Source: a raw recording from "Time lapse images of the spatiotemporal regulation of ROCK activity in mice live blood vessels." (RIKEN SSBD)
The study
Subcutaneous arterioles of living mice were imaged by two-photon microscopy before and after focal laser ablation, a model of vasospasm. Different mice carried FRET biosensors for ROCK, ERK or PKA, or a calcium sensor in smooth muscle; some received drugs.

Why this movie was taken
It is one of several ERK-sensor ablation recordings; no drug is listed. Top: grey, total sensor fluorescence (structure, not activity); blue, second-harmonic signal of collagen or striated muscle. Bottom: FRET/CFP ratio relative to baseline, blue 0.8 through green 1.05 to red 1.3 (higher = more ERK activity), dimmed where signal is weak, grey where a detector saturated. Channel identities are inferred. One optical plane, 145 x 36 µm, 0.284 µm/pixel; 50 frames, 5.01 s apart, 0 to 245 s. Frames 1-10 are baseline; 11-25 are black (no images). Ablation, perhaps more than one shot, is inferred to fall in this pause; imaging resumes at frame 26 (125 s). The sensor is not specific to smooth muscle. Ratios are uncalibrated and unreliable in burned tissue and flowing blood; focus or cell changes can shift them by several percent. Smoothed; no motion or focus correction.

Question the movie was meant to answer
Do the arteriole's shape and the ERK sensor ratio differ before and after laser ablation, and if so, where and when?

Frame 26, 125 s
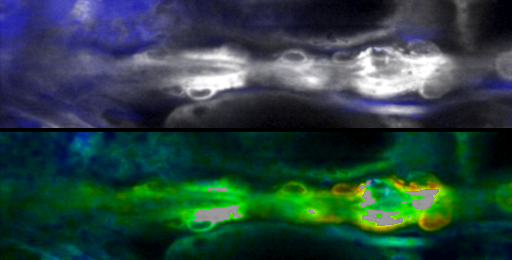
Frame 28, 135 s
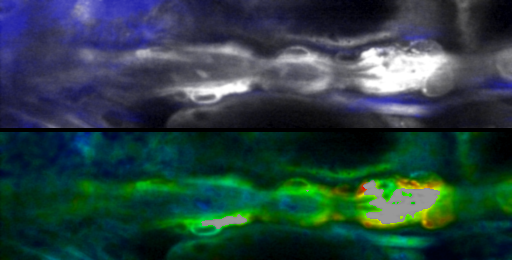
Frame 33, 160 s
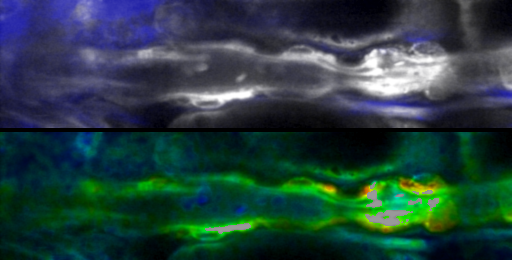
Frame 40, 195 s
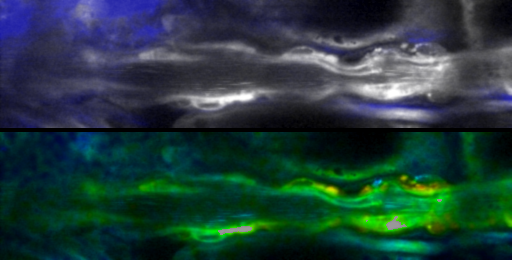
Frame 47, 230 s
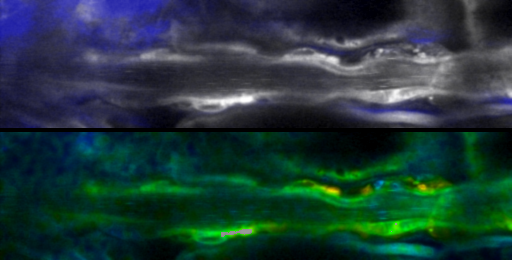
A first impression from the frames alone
The lasting stenosis is a one-sided inward fold over the site of a vanished mural cell, so it may be wall detachment and not muscle tone. Seen: a rounded high-ratio cell at the neck at 125 s dims away by about 145 s and leaves a dark gap. The upper wall there then stays bowed into the lumen as two parallel bright layers, with a dark pocket behind it and second-harmonic signal along the pocket in later frames. The opposite wall recovers much more. Established: ring contraction of wrapped muscle usually narrows both sides. Inference: the inner wall may have come away from the adventitia, with fluid or an emptied cell behind it, making a structural stenosis that a relaxant would not fully reverse. Local contraction with an oblique cut remains possible.

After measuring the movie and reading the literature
Injured artery wall dents inward, probably without detaching
After laser injury in one movie, one side of a small artery stayed dented inward over a rounded wall cell that had faded, but its collagen sheath bent in with it and the channel was still reopening when the movie ended, so a local contraction with one emptied cell fits better than a wall that has come loose; the cause itself was not tested.

Tests that are missing come first. Cell death, muscle identity and reversal by a relaxant cannot be tested: the movie has one sensor, one plane and no drug. Wall thickness before and after injury is insecure at the neck, where baseline wall signal is saturated and baseline second-harmonic signal is weak.

The first reader's structure is real. At 125 s a rounded yellow-orange cell lies outside the bright wall layers and beneath the collagen sheath. It dims over about 20 s and leaves a dark pocket that stays near 14 um2 to the end. Two bright layers curve into the lumen below it. The lower wall returns to its baseline distance from its own sheath, while the upper wall stays inward. But the stenosis is not shown to be lasting: the neck goes from 16.2 um to 3.4 um and back to 8.0 um, still widening. The next segment is also narrowed.

If the inner wall had detached, sheath-to-lumen distance should be larger at the pocket than beside it. It is 6.3 um in both places, and larger by more than 1 um in 0 of 15 frames. The sheath and the perivascular layer also bend inward. One measurement goes the other way: perivascular layer to brightest wall layer grows from 4.4 to 6.7 um at the neck and hardly at all to its left. Loss of fluorescence from the outer cell would shift the brightest layer inward, and the lumen-edge distance does not grow, but detachment stays possible at about 15%.

The best-supported reading, about 65%, is that the whole wall was drawn in by local contraction and one rounded mural cell lost its soluble sensor, leaving a dark profile as deep as its bright neighbour. This keeps the reader's 'emptied cell' and not the detachment. An oblique section may add to the lopsided look.

The full motif is in 0 of 3 other ERK movies. In 200625_07 a rounded cell at a lasting neck fades without leaving a fold; a box over it falls from 27.4 to 9.8 while another cell's rises. In 200625_06 a one-sided bow persists over a cell outline already present at baseline, beside a clot. So fading and folding can occur apart, which weakens any claim that one causes the other.

The source paper was not found. The nearest opened paper reports capillary laser injury with sustained upstream constriction over days; what remains new is one indentation beside one fading cell.

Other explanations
1. Detachment within or under the upper wall, with fluid behind it: about 15%. For: dark space behind bowed layers; the 4.4 to 6.7 um increase at the neck only. In two other movies narrowed walls do stand off from tissue below: 200625_07 (lower wall y 102 to 59-62) and, by eye, 200625_06 (dark space under the raised lower wall). Against: equal sheath-to-lumen distance in the neighbour, sheath and perivascular layer drawn in, constant pocket.
2. Oblique or shifted section through a curved constriction: about 15%, and a likely contributor. For: single plane, inconsistent regional shifts across the pause. Against: the pocket forms over 20 s where a seen cell dims and keeps its place for 100 s.
3. Cell moved out of plane instead of leaking: about 4%. Not separable without a stack; dimming in place argues against it.
4. Display artefact: about 1%. The wall is saturated at baseline only; later neck layers and pocket are unsaturated.
A fixed stenosis that a relaxant would not reverse was not testable; unaided reopening counts against it.

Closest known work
Nearest opened: PMC11406265 (passages). Same: focal two-photon vessel injury, mural cell loss, lasting calibre change. Differs: brain capillaries, days, constriction upstream and dilation where pericytes were lost; no wall-layer geometry in the passages read. Left as new: a one-sided indentation beside a fading mural cell within minutes, n = 1.
PMC9481242 (opened; no match for asymmetr/eccentric/ablat/pinch): optogenetic arteriole constriction, abstract only used. Differs: no injury.
PMC9722793 (opened; no matching passage): necroptosis FRET mouse, loosely related.
PMC7383902 (passages): review of FRET intravital imaging; no arteriole ablation in passages read.
PMC4188025 (abstract only): FRET calcium imaging of mouse ear arterioles; no injury.

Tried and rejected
Could averaging or sectioning have made it? Not by averaging: the paired test uses single frames, and pocket and fold are visible in raw single frames. The supplied smoothing blurs edges by about a pixel, so sub-micron differences mean nothing. A single plane could make a symmetric constriction look one-sided.
Withdrawn: the earlier claim that 200625_06 reopened without a lasting fold (a bow persists); and the opposite-wall orange spot as support for cell loss. That spot dims 31 to 22 and recovers to 31, and all three hue regions drift toward green.
Failed: regional registration; first pocket area, 33-43 um2, touching its box; perivascular ridge in frames 26-32; lower SHG ridge, double in frames 26-34; automatic oval detection in 200625_06 returned nothing, so that case is by eye. Outlier ridge picks enlarge the spread in a check (for example neighbour 8.8-9.1 um in frame 39; neck 0.0 um in frame 36 at the highest threshold). In 200625_07 the fixed box partly lost the moving wall; fading was checked by eye.

